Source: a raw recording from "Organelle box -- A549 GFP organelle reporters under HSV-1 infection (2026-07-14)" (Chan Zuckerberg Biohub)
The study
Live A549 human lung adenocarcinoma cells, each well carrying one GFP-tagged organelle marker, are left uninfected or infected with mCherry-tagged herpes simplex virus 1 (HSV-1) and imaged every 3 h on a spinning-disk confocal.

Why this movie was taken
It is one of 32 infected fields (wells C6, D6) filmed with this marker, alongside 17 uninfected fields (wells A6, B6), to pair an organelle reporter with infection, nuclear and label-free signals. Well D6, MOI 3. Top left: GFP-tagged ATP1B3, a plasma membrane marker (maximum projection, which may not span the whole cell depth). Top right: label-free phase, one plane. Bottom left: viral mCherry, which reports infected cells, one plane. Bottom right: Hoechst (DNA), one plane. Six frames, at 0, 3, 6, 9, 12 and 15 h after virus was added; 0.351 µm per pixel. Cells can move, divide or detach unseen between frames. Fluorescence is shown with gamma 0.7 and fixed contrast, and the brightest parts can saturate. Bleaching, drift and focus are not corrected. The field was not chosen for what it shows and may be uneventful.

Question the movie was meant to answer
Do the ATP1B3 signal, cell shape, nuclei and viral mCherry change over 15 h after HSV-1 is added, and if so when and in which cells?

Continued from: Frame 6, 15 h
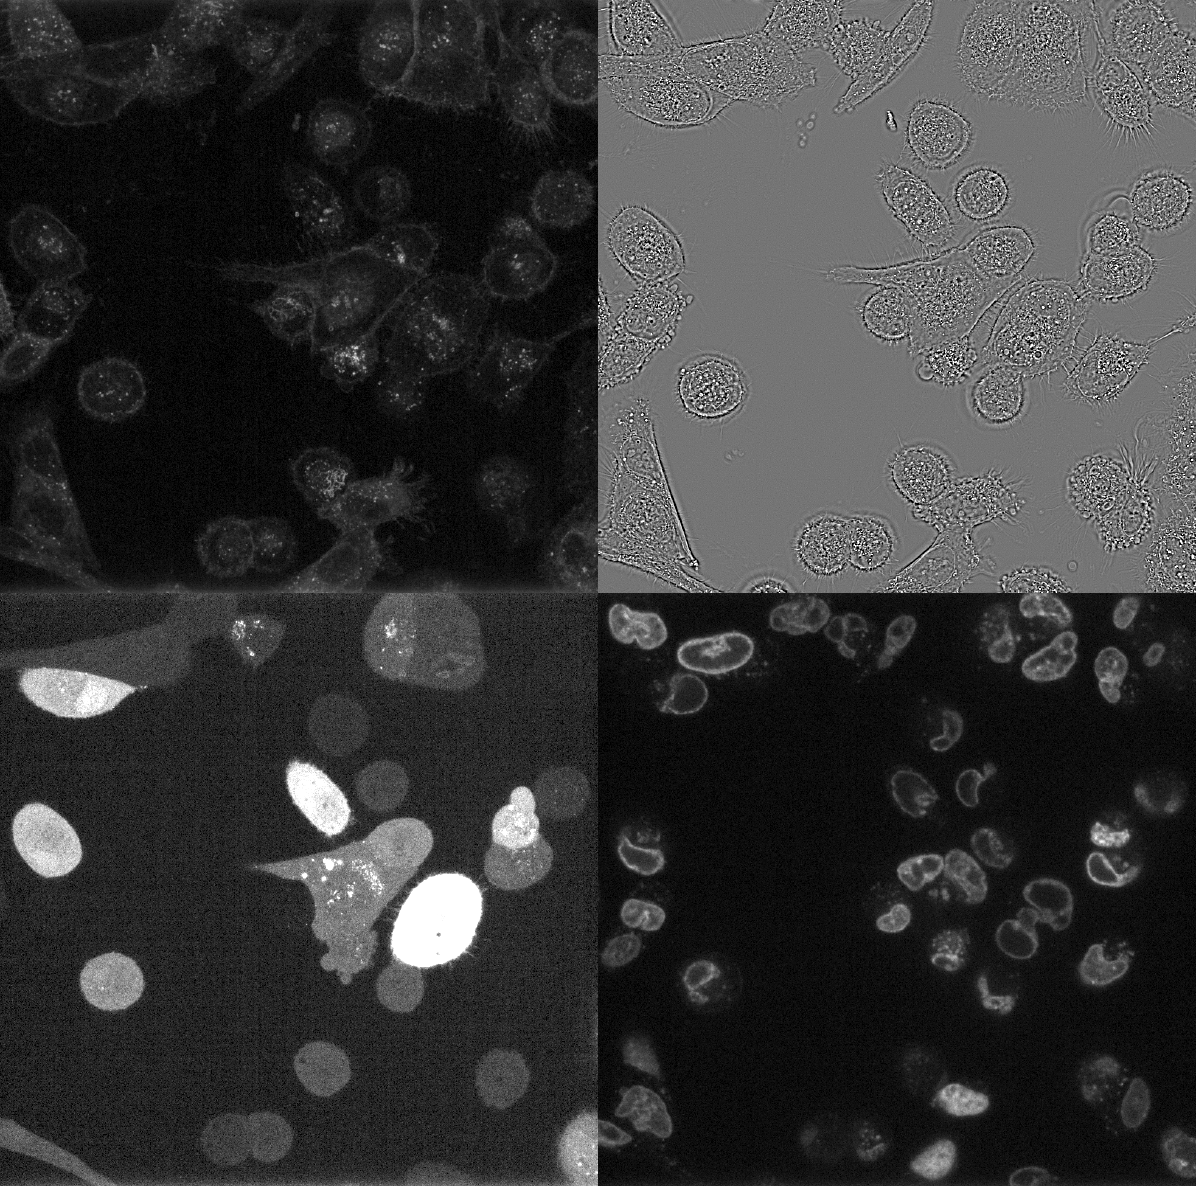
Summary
HSV-1 converts the nucleus into a site of viral transcription and DNA replication; its growing replication compartments push host chromatin to the nuclear edge (PMC6832731), and it remodels the cell surface partly by destroying a trafficking factor (PMC7539533). Here A549 cells began as an adhesive sheet outlined by ATP1B3, the Na⁺/K⁺-ATPase β3 subunit. At 0 and 3 h no cell showed mCherry, and the few rimmed nuclei at 3 h were hardly more common than in uninfected fields. At 6 h one cell became clearly mCherry-positive over nearly hollow nuclear lobes, while the whole sheet contracted and blebbed. At 9 h expression appeared in scattered cells, most with rimmed nuclei, and several cells stood isolated and round. By 12 h the first cell saturated the display and new cells had turned on. By 15 h mCherry was widespread but very uneven, many nuclei held DNA as rims or crescents, and ATP1B3 was faint at edges and concentrated in central puncta. Uninfected sheets instead closed their gaps, kept dividing, kept filled nuclei and held most of their ATP1B3. Probably viral replication compartments displaced the chromatin, while weakened adhesion rounded the cells. Bright cells kept their mCherry, so widespread lysis was not evident.

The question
Yes: all four change, at different times. The mCherry is absent at 0–3 h, obvious in one cell and faint in two at 6 h, and covers roughly 2, 8, 17 and 29% of the field at 6, 9, 12 and 15 h. Nuclei become rimmed from 6 h, mainly in mCherry-positive cells by 9 h; cells at 12 and 15 h turned positive as filled nuclei hollowed, and uninfected nuclei did not follow this course. Shape changes from 6 h, before the reporter in many cells; several round cells became positive only at 15 h. Cell cover fell from 78% to about 55%, whereas it rose above 90% in two uninfected fields. ATP1B3 per cell area fell to about a quarter, against 65–80% in those fields, and two other infected fields behaved like this one. Bleaching therefore explains only part of the loss. The movie cannot separate degradation, internalisation and rounding out of the imaged depth, nor show that each mCherry-negative cell that contracted was infected.

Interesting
1. The tapered cell and its central neighbour had equal mCherry at 9, 12 and 15 h and lost the ATP1B3 line between them by 12 h; a small cell pressed against them kept its contact and stayed nearly negative. Viral glycoproteins may have fused the first two. Confidence is moderate to low: their mCherry was already equal while the line was intact, and an upper pair that was even at 12 h had a sharp step at 15 h. Clinical isolates rarely form syncytia (PMC13556964). Mixing differently labelled cells, photobleaching one partner, or blocking glycoprotein B would test this.

2. mCherry takes two forms: mostly diffuse in the rounded and oval cells, but with bright clusters in the first cell at 6 and 9 h, the tapered group from 9 h and a small upper cell at 15 h. In the first cell the clusters lie over emptied nuclear lobes; in the tapered group they lie over one hollow nucleus at 9 h and over the neighbour's filled nucleus at 12 h. They could mark replication or assembly sites. The pattern is clear; its meaning is a guess. Identifying the tagged protein and co-staining capsids, Golgi and ICP8 would help.

3. Small Hoechst spots surround many nuclei by 9–15 h, though some were there at 0 h. They could be mitochondrial DNA, nuclear fragments, viral DNA or contaminating mycoplasma. Confidence is low. A mycoplasma test, viral DNA FISH and lamin staining, with uninfected controls, would separate these.

